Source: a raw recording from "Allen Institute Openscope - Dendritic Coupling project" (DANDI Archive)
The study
The authors image distal apical dendrites and cell bodies of layer 2/3 or layer 5 pyramidal neurons in visual cortex of awake mice, to ask whether dendrite-soma coupling depends on how well visual input matches predictions. Mice were habituated to Gabor-patch sequences and natural movies, whose patterns were violated in later sessions.

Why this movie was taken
It is one excerpt of many recordings, not chosen for its content, so it may be uneventful. Head-fixed female mouse, 88 days old (Rbp4-Cre;Camk2a-tTA;Ai93), posteromedial visual area; two-photon GCaMP6f in layer 5 pyramidal neurons (brighter when calcium rises). Two planes recorded simultaneously: left, nominal depth 19 µm, aimed at apical dendrites; right, 343 µm, aimed at cell bodies. Bright cells can ghost at the same spot in the other panel. Blank screen 0 to 9.8 s; then regular 'fixed' Gabor sequences to 50.2 s (four 0.3 s images, then 0.3 s blank, every 1.5 s), no violations. Recorded running speed is 0 throughout. Motion-corrected and denoised by the authors; 3 raw frames (9.5 Hz) averaged per frame, about 0.32 s each, which blurs fast events. Contrast is fixed but set separately per panel; panels are cropped and shrunk, orientation may be altered. Scale not recorded.

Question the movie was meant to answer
What calcium activity appears in each plane during the blank screen and the regular Gabor sequences, and does activity in the two planes appear related?

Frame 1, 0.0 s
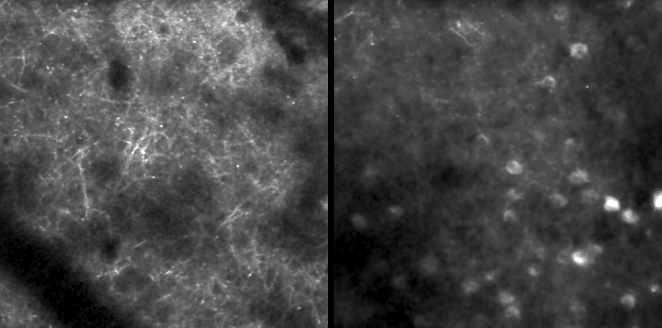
Layer 5 pyramidal neurons span the cortex: their cell bodies sit deep, while each sends an apical dendrite to branch as a tuft near the surface. Inputs near the soma tend to carry feedforward drive, whereas the tuft receives much long-range feedback. From other work, spikes open voltage-gated calcium channels at the soma and can back-propagate up the trunk, while tufts can generate their own calcium and NMDA spikes, so the two compartments may act together or partly apart. GCaMP6f reports the calcium that results, and the experiment asks how this coupling behaves when visual input is predictable, here starting from a blank screen.

In the superficial plane, fine, beaded processes form a dense tangle, with a few longer dendrite segments, interrupted by unlabelled blood vessels. In the deep plane, several somata show a bright cytoplasmic rim around a dark nucleus, as expected of a largely nucleus-excluded indicator at modest calcium. A few neurons are bright throughout; they could be firing, or could simply express more indicator, with sensor filling the nucleus. One frame cannot separate these, nor show which tuft belongs to which soma. It therefore sets a baseline: spontaneous activity is possible without patterned stimulation, but only later changes in brightness can demonstrate it.

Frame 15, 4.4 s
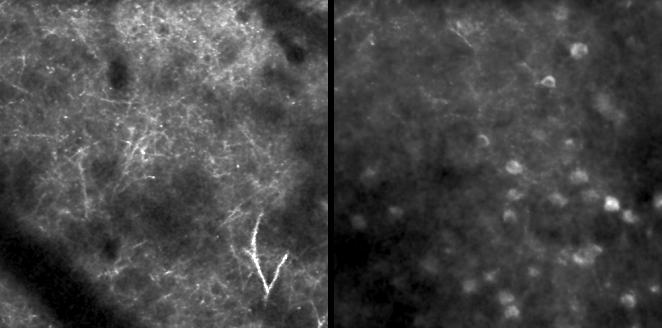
With the screen still blank, layer 5 neurons are active spontaneously, in brief, sparse events. Two of the deep somata that began bright, one at the field's edge and one in the lower cluster, dim over about 2 s, so their initial glow was at least partly calcium being cleared; a neighbouring soma fades less and stays bright, consistent with high expression or sustained firing. A lower-edge soma flares at 1.6 s and has lost about two thirds of its rise by 2.8 s, probably after a short burst of spikes.

In the superficial plane, separate dendrites light in turn: a short segment at 0.3 to 0.6 s, then at 1.6 s a descending process near the centre and a curved one beside the lower small vessel, then a forked dendrite at 4.4 s. Filling of both arms suggests a branch-wide calcium event, from back-propagating spikes or a local dendritic spike, rather than one synapse. At 1.6 s soma and dendrites rise in the same frame, and the dendrites dim by 2.2 s, well before the soma. At 4.4 s the clearest deep change is a blurred patch, perhaps an out-of-focus cell. Neither pairing establishes a shared neuron.

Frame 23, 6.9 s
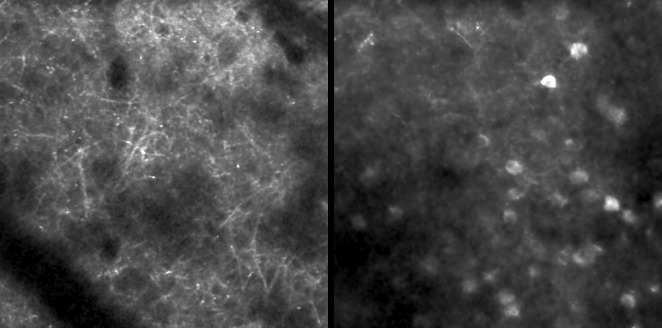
The two compartments continue to be active at mostly separate moments before any patterned stimulus. In the superficial plane, the forked dendrite peaks at 4.7 s, then both arms fall together, to about half by 5.0 s and under a fifth by 5.4 s, as expected of a single branch-wide calcium event being cleared. A short segment beyond the large vessel lights at 5.4 s, and a thin dendrite beside the fork at 5.7 to 6.0 s, fading by 6.3 s without the fork reigniting, so it may be another neuron's branch or an independently active one.

In the deep plane, one soma brightens sharply between 6.3 and 6.9 s, probably from a spike burst, and a second nearby joins at 6.9 s. The first changes from a rim to nearly filled, showing that strong activity alone can hide the dark nucleus, partly through blur and display saturation. The hazy patch brightens most at one end at 4.7 s, rising and falling with the fork, and most at the other at 6.9 s, so it is probably two out-of-focus cells, not one.

No comparably strong superficial event accompanies the somatic burst; its tuft may be quiet or lie outside this thin plane.

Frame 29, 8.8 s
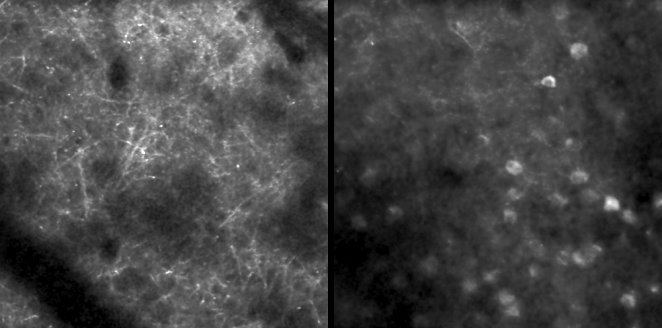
The most active layer 5 soma fires again before its first calcium load has cleared. It stays high through 7.3 s, brightens further at 7.6 to 7.9 s along with the stub of a process leaving it, then falls, and its dark nucleus is visible again by 8.8 s. This supports the earlier reading that activity had hidden the nucleus. A second spike burst probably added to the first. The nearby soma and the hazy patch only fade, so the renewed burst is not shared with them.

Superficial dendrites light more briefly. A branched dendrite flashes at 7.9 s and is largely dim by 8.2 s, when curved segments near the centre and top brighten, along with a short piece beyond the large vessel. Thin branches probably clear calcium faster than somata because of their high surface-to-volume ratio.

The 7.9 s flash overlaps the somatic peak, but most superficial events come as that soma declines, so a shared neuron remains unproven. The screen is still blank, so these events are spontaneous with respect to patterned stimuli.

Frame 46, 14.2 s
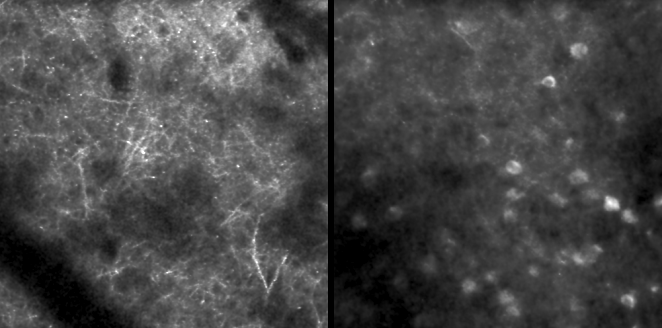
The first Gabor sequences do not recruit the layer 5 population together; activity stays sparse. The previously bursting soma has dimmed by 9.8 s, when the patterns begin, then is bright again at 10.7 to 11.0 s and stays raised through 13.3 s, before falling by 14.2 s. It probably fired repeatedly, replenishing calcium as it cleared. A visual response is possible, but this cell burst just as readily to a blank screen, so timing alone does not show it.

In the superficial plane, short segments light at 11.4 s, including the one beyond the large vessel that also lit on the blank screen. At 14.2 s the V-shaped dendrite that was active at 4.4 s reignites along both arms, consistent with another branch-wide event. That soma is already dimming, so they appear uncoupled here. The hazy deep patch brightens too, but mainly at the end that stayed weak at 4.4 s; the end that rose with the dendrite then now barely changes. The repeat therefore does not support that out-of-focus cell as the dendrite's soma.

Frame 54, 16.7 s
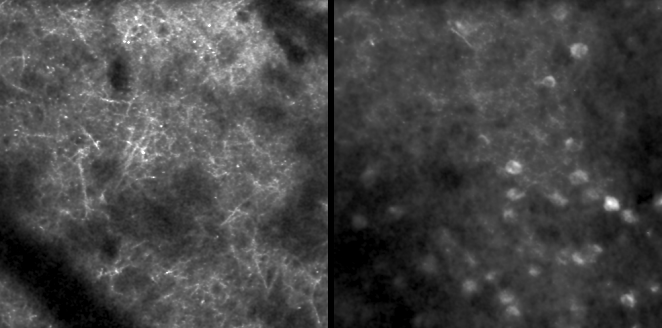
The V-shaped dendrite completes a brief, branch-wide calcium event. Both arms brighten together to a peak at 14.5 s and are near baseline by 15.1 s, so the calcium entered along the whole visible branch and was cleared quickly. A back-propagating spike burst or a dendritic spike would fit; a single synaptic input would not. It rises near the expected start of a Gabor sequence, but the next sequence, at about 15.8 s, does not reignite it, so it is not a reliable response to each repeat.

In the deep plane, two separate lower somata flare with that peak at 14.5 s and fade within about a second, making them candidate partners, although neither brightened with this dendrite's event at 4.4 s. A broad, slightly blurred soma is bright at 15.1 to 15.5 s and fades by 15.8 s, while the V is already dim, making this soma an unlikely source. By 16.4 to 16.7 s, short superficial segments light near the large vessel and then elsewhere; a lower soma rises modestly with an oblique segment at 16.7 s. Activity remains sparse and loosely related between planes.

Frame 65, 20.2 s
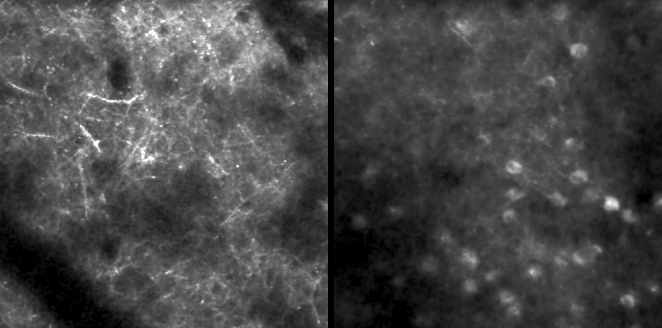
Several superficial dendrites now reach high calcium within two frames, the most concerted tuft activity in this stretch. Before that, single branches flash alone: one near the surface plane's edge at 18.0 s is nearly dark by 18.3 s, and a forked one at the opposite corner peaks at 18.9 s and fades by 19.6 s, just after a deep soma fires at 18.6 s. From 19.9 s a long dendrite beside the small vessel, an oblique segment below it and central patches brighten together, peaking at 20.2 s. They could be pieces of one tuft crossing this thin plane, or several neurons sharing input. The oblique segment also lit at 16.7 s, with much weaker signal in the long one, so the two need not be equally recruited.

Two lower deep somata rise over the same two frames. The stronger also rose with the oblique segment at 16.7 s, and this repeat makes it a better candidate partner than a single coincidence would, without assigning it. The event begins before the sequence expected at 20.3 s, so that onset cannot have triggered it.

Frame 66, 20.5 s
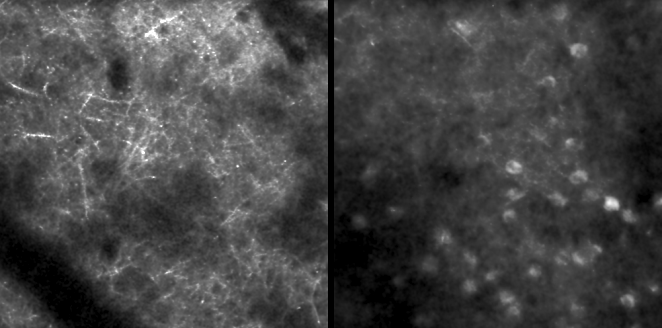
The concerted dendritic event ends within about 0.3 s, while a second set of branches peaks. The long dendrite beside the small vessel and the oblique segment fall together to about a quarter of their peak. Their shared rise and fall strengthens the case for a common burst or common input, without proving a single tuft. The arm meeting the long dendrite at its bend, already lit at 20.2 s, brightens further as the rest dims, so it is probably another neuron's crossing branch, or a branch activated separately.

Near the top of the superficial plane, a dendrite flares, and short segments toward the opposite edge from the large vessel, which had also begun at 20.2 s, intensify. The two sets therefore overlap rather than hand over cleanly. In the deep plane, both candidate somata dim with the first group, keeping them plausible partners, while a neighbouring soma that had been rising since 19.9 s brightens with the second. The second set peaks close to the expected sequence start but began before it, which fits ongoing spontaneous firing at least as well as visual drive.

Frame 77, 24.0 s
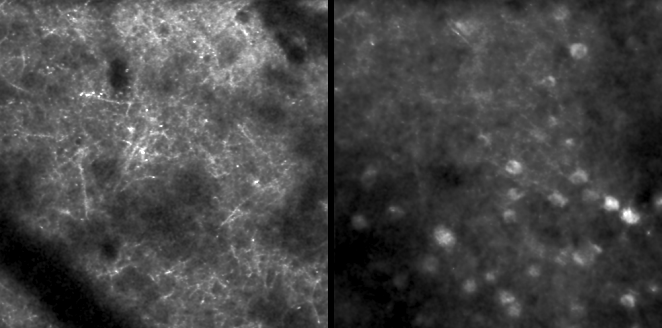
The network falls quiet, then two layer 5 somata flare in quick succession while separate superficial processes light up. The dendrites active at 20.5 s are near baseline by 21.1 s, and the superficial plane stays subdued through 23.4 s, although new sequences should start near 21.8 and 23.3 s. Predictable repeats therefore do not reliably drive the visible tufts.

In the deep plane, a small soma brightens from 22.7 s, peaks at 23.0 s and fades by 24.0 s, with no clear dendritic partner. A distant soma then brightens sharply at 23.7 s, and the neighbour of the persistently bright soma follows at 24.0 s, probably through spike bursts. The persistent soma does not rise with its neighbour, so adjacent cells need not share strong drive.

A row of puncta beside the small vessel lights from 23.7 s with the distant soma, while short segments on the far side of the tuft plane, one beside the upper vessel, appear only at 24.0 s with the other. The puncta may be spines, dendritic beads or axonal boutons. Their timing fits coordinated soma-tuft activity or shared input, but one coincidence cannot link them.

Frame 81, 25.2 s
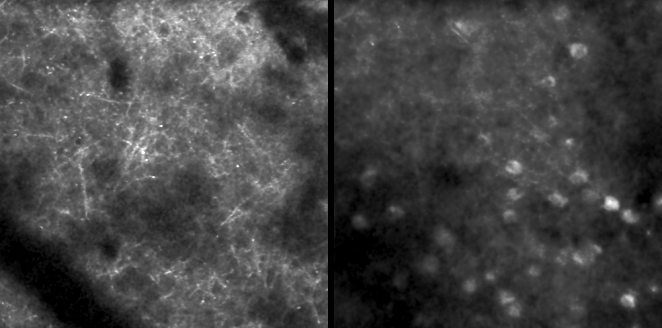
The two layer 5 somata that fired in succession now clear their calcium without firing strongly again. The distant one keeps about three quarters of its rise at 24.3 s and less than half by 24.6 s, still declining by 24.9 s. The neighbour of the persistently bright soma falls faster, to a plateau by 24.6 s, with a darker interior showing again. A single fall fits one short spike burst in each, followed by calcium extrusion and buffering, with the sensor's own decay setting part of the pace; the slower cell may have fired for longer. The persistent soma barely changes, which favours high expression or a sensor-filled nucleus over repeated bursts, though steady firing remains possible.

The superficial puncta row and central spots dim sooner, the row losing about half its signal by 24.3 s, as expected of small compartments. A few spots near the top of the plane light at 24.3 to 24.6 s as the somata decline, so they probably belong to other activity. The sequence expected near 24.8 s recruits no visible group; only a lower soma brightens by 25.2 s, without a clear superficial partner.

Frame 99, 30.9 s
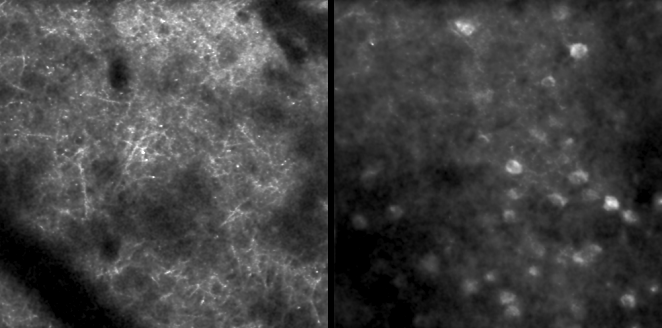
Layer 5 activity passes from cell to cell rather than recruiting the population. At 27.1 s two well-separated somata flare together, and a compact cluster of superficial segments lights near the top of the tuft plane; a third soma follows at 27.5 s and a fourth at 27.8 s. The first three somata and the dendritic cluster are near baseline by 28.1 s, consistent with brief spike bursts and a local or branch-wide dendritic calcium event. The first coincidence makes a soma-tuft pairing possible, but the same area of tuft had lit at 24.3 s without either soma, which weakens it.

A rimmed central soma then brightens strongly at 30.0 s, nearly hiding its nucleus, and has lost most of that signal by 30.3 s, probably after one short burst. No comparable superficial flare accompanies it; its tuft may be quiet or outside the plane. As it dims, two somata in the upper part of the deep plane brighten, again without an obvious dendritic partner. Different cells fire across successive identical sequences, so predictable input evokes no visible common response, though sparse, cell-specific tuning could still contribute.

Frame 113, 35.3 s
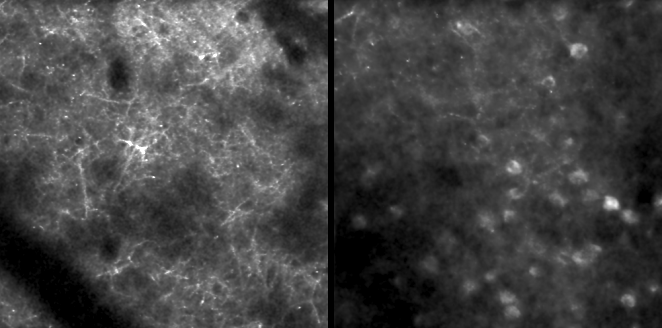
One upper layer 5 soma fires far more strongly than before, together with a cell in the lower cluster. The upper soma eases after its 30.6 s activity, then saturates across the cell body at 32.8 to 33.1 s, probably through a spike burst, and has lost most of that rise by 33.8 s. The lower-cluster cell peaks at 32.8 s and fades by 33.8 s; the other upper soma shows only minor changes. No comparable superficial event accompanies these peaks.

The tuft plane becomes active as that calcium clears. Forked and curved processes beside the lower small vessel brighten modestly at 33.5 to 33.8 s, with a small rise in the lower-edge soma. Separately, a central branched dendrite turns on at 35.0 s and is stronger at 35.3 s, while segments light near the top. A hazy soma left of the lower cluster rises at the same time, making it a candidate partner.

In the deep plane, a thin process at the edge lights from 33.5 s, peaking at 34.7 s, and finer beaded ones follow by 35.3 s. These may be active dendrites or axons, though a slight focal shift could contribute. Sequences expected near 33.8 and 35.3 s make visual drive possible, not demonstrated.

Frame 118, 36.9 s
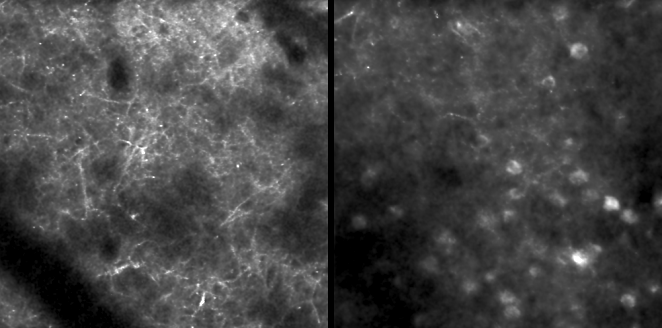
A soma in the lower layer 5 cluster now fires strongly, at the same time as several separate superficial processes. It changes little through 36.3 s, then nearly saturates by 36.6 s and is still high at 36.9 s, probably after a spike burst whose calcium has not yet cleared. Its immediate neighbours do not flare with it.

In the tuft plane, a short, thick process near the lower edge, a spot below the centre and the forked dendrite beside the lower small vessel brighten over the same two frames. None lies at the soma's matching position, so ghosting is unlikely; back-propagating spikes or shared input could link them, but ownership remains unknown. The central branched dendrite instead declines, staying bright through 36.3 s before fading. This slower course supports sustained or repeated drive there.

The soma rises before the sequence expected near 36.8 s, so that onset cannot have triggered it; late input from the previous sequence or spontaneous firing could.

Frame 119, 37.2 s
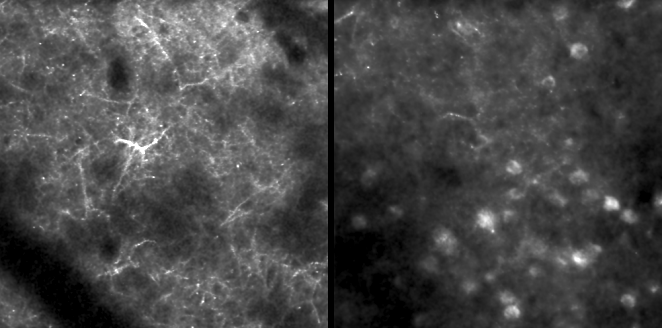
Layer 5 activity now spreads to a more concerted set of tuft branches and somata. The central branched dendrite, which had been fading, reignites along several arms at once and nearly saturates, consistent with a dendritic spike or back-propagating burst. Two long segments near the top of the tuft plane and the curved process beside the lower small vessel also light, so other branches, or perhaps other neurons, join it.

In the deep plane, two hazy somata left of the lower cluster brighten together, one with a bright spot at its edge that may be an emerging process. Two more brighten at the plane's upper and lower edges, while the soma that flared at 36.6 s begins to clear. Two pairings repeat here: the stronger hazy soma also rose with the central dendrite at 35.0 s, and the lower-edge soma and curved process also lit together at 1.6 s. That makes shared neurons or shared input more likely than chance overlap, though ownership remains untraced. A faint deep V appears at the central dendrite's matching position and is probably its ghost.

This surge follows the sequence expected near 36.8 s by a plausible visual delay, though earlier repeats evoked nothing comparable.

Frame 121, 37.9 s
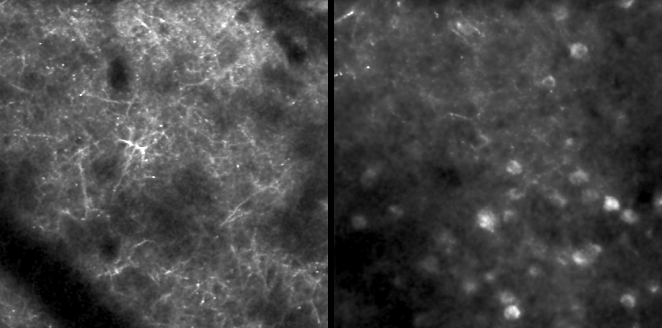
The concerted calcium surge peaks at 37.6 s and then collapses, with dendrites clearing faster than somata. In the tuft plane, the two upper segments brighten further and meet at a bend, so they are probably one dendrite, and they fall together to near baseline by 37.9 s. A process descending from the central dendrite also fills at the peak. It lit with the curved process at 1.6 s, when the central arms were dark, and stayed quiet at 35.3 s, when those arms were bright, so it probably belongs to a different neuron crossing there. The central arms keep some signal, perhaps because thicker dendrite clears more slowly. Processes near the lower edge flash and fade on the same schedule.

In the deep plane, the stronger hazy soma and the lower-edge soma saturate or nearly so at 37.6 s and remain raised at 37.9 s, as the central dendrite and the curved and descending processes, respectively, peak with them. The second hazy soma is already fading at the peak, so the pair diverges. The faint deep V brightens and dims with the central dendrite, supporting a ghost.

The surge subsides while the sequence should still be running, so it is at most transient drive.

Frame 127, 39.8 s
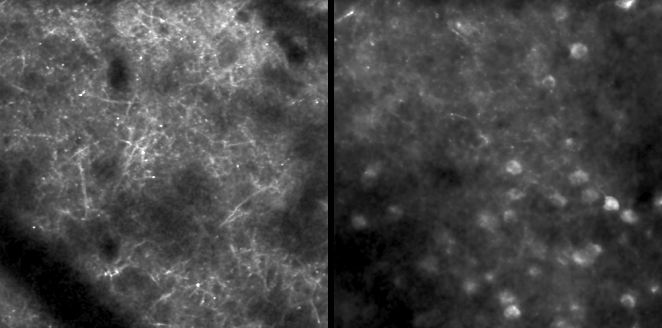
Tuft activity moves quickly from branch to branch while the somata of the earlier surge finish clearing. At 38.2 s, a long dendrite near the top, curved segments below it and a process beyond the upper vessel brighten; the long dendrite is largely dim by 38.8 s. At 38.5 s a different forked dendrite, lying between the V-shaped one and the upper vessel, ignites along both prongs together with a short process near the lower edge. It stays bright at 38.8 s and is near baseline by 39.1 s, another brief, branch-wide event, while the V itself stays dark. Short, whole-branch calcium events are therefore not peculiar to one dendrite.

No deep soma flares comparably with this fork; its soma may lie outside the field, or the event may be local to the tuft. An upper-edge soma brightens strongly at 39.4 to 39.8 s, alongside a diffuse glow that is probably out-of-focus neuropil or a cell.

The fork lights just after the sequence expected near 38.3 s, but many similar repeats left it quiet.

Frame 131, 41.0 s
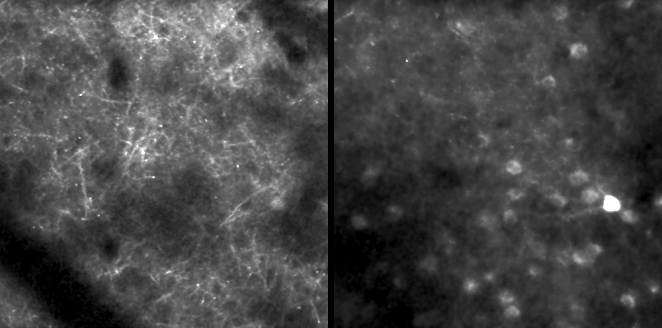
One layer 5 soma, the persistently bright one, now fires strongly while the visible tufts stay nearly quiet. It changes little through 40.4 s, rises slightly at 40.7 s, then saturates by 41.0 s, probably through a spike burst. Its large rise shows that high baseline expression cannot be the whole explanation for its brightness. Two processes leaving it light as well, the longer one faintly from 40.4 to 40.7 s; lying in the somatic plane, they are probably proximal dendrites filled by back-propagating spikes. The soma on one side brightens from 40.7 s, before this cell saturates, so it was probably active itself; the one on the other side does not.

Only faint brightening appears along a few upper superficial branches. The round patch that appears there at 41.0 s matches this soma's position, so it is probably a ghost; a spot beside a long dendrite peaks earlier, at 40.7 s. The upper-edge soma and earlier tuft segments clear. This burst comes late in the sequence expected near 39.8 s, so it is not an onset response.

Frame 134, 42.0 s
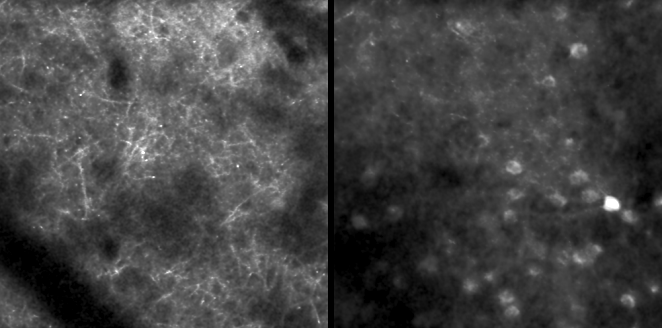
The strongly active layer 5 soma begins clearing its burst, with its processes leading the cell body. Soma and both processes stay bright through 41.3 s; the processes then weaken by 41.7 s and are faint by 42.0 s, while the soma still nearly saturates the display, with only its margin dimming. The processes fading along with this cell strengthens the case that they are its proximal dendrites, whose higher surface-to-volume ratio probably speeds clearance. The matching superficial patch is clear at 41.3 s, weaker at 41.7 s and much reduced by 42.0 s. That supports a ghost and suggests somatic calcium is falling well before the saturated image shows it.

The adjacent soma that had risen with it dims by 41.3 to 41.7 s, so any shared drive was brief. In the tuft plane, an L-shaped branch near the top and a hooked one below it brighten weakly at 41.3 s and fade by 41.7 s, in step with the processes. They could be tuft branches only lightly reached by the burst, or other neurons' dendrites. The sequence expected near 41.3 s recruits no visible group in either plane.

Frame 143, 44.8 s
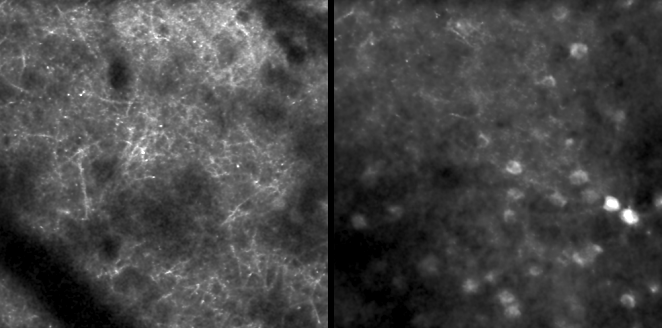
The strongly active layer 5 soma fires again before its first calcium load has cleared, interrupting the decline that began by 42.0 s. By 42.3 s its saturated area expands and its proximal processes relight, so a second burst probably added to the first. Its superficial ghost returns, brighter than before, supporting a real and larger somatic rise. Dendritic segments near the top and along the far side of the tuft plane flash with it, and are largely dim by 42.9 s. They include the same L-shaped and hooked branches that lit weakly with the first burst. The repeat, stronger with the stronger burst, makes these branches plausible parts of this cell's tuft, recruited more fully as somatic firing intensifies; shared input remains possible.

The soma then clears slowly through 44.8 s. Its quieter neighbour barely changes until 44.5 s, then nearly saturates by 44.8 s as the first continues falling, so the two bursts are not synchronous. A dendrite beside the upper vessel brightens faintly with the neighbour. Superficial puncta near the small vessel also rise, peaking after it. Its burst follows the sequence expected near 44.3 s, yet most repeats left it quiet.

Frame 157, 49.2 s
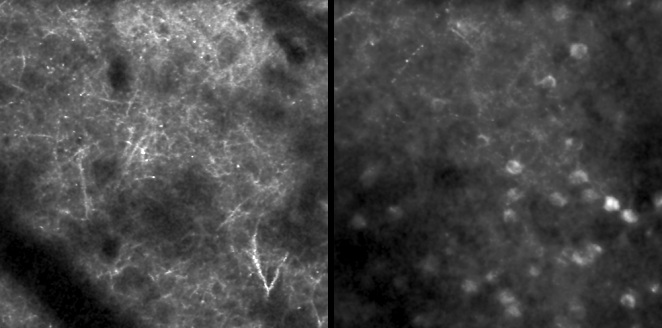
Neighbouring layer 5 neurons take turns rather than fire together. The soma that rose at 44.8 s peaks by 45.1 s and has lost more than half of that by 45.8 s. The same soma then bursts again, more strongly, saturating from 46.4 to 47.0 s with processes leaving it, while the previously active cell only keeps clearing, to a plateau by 48.6 s with internal structure visible again. The second burst on incompletely cleared calcium repeats the pattern its neighbour showed at 42.3 s.

Also at 46.4 s, a branched dendrite near the upper vessel and two short segments flare strongly, and all are dim by 47.0 s. Parts of this set lit faintly with the same soma's weaker bursts at 24.0 and 44.8 s. A repeated partner that strengthens with somatic firing fits back-propagating bursts invading the cell's own tuft, though shared input is possible. A lower-edge soma also flares at 47.3 s. In the deep plane, a beaded process, probably an axon, is faint at 44.8 s, clear by 46.1 s and persists; a slight focal change could contribute.

At 49.2 s, the V-shaped dendrite ignites along both arms without a matching somatic burst. This again fits branch-wide activity from a dendritic spike or an unseen soma. It follows the sequence expected near 48.8 s, but most repeats left it quiet.

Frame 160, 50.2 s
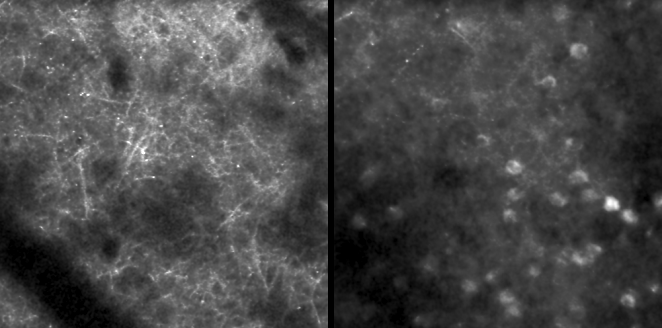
The V-shaped dendrite ends its event almost as abruptly as it began. Both arms lose most of their signal together by 49.5 s and are close to baseline by 49.9 s, while no deep soma flares. This third event, after those at 4.4 and 14.2 s, has the same shape and brevity, supporting a stereotyped, branch-wide calcium influx with rapid clearance. The first came on a blank screen, so patterned input is not required. In primary visual cortex, almost all layer 5 tuft events are also seen in the soma [PMC6974354], so back-propagation from a soma outside the deep field is the likelier origin, though a local dendritic spike remains possible.

The persistently bright soma barely changes over the same second and its neighbour declines slowly, so their signal is probably a high resting level plus residual calcium. Only a few puncta near the upper small vessel brighten slightly from 49.9 s, probably boutons, spines or dendritic beads.

Across the recording, both planes show sparse, changing activity on the blank screen and during the regular sequences. Onsets in the two planes tend to share frames, and a few dendrite-soma pairs repeat (the lower-edge soma with the curved process, the hazy soma with the central dendrite, the late-bursting soma with the upper-vessel dendrite). This supports coupling or shared input, but nothing here traces a branch to its soma.

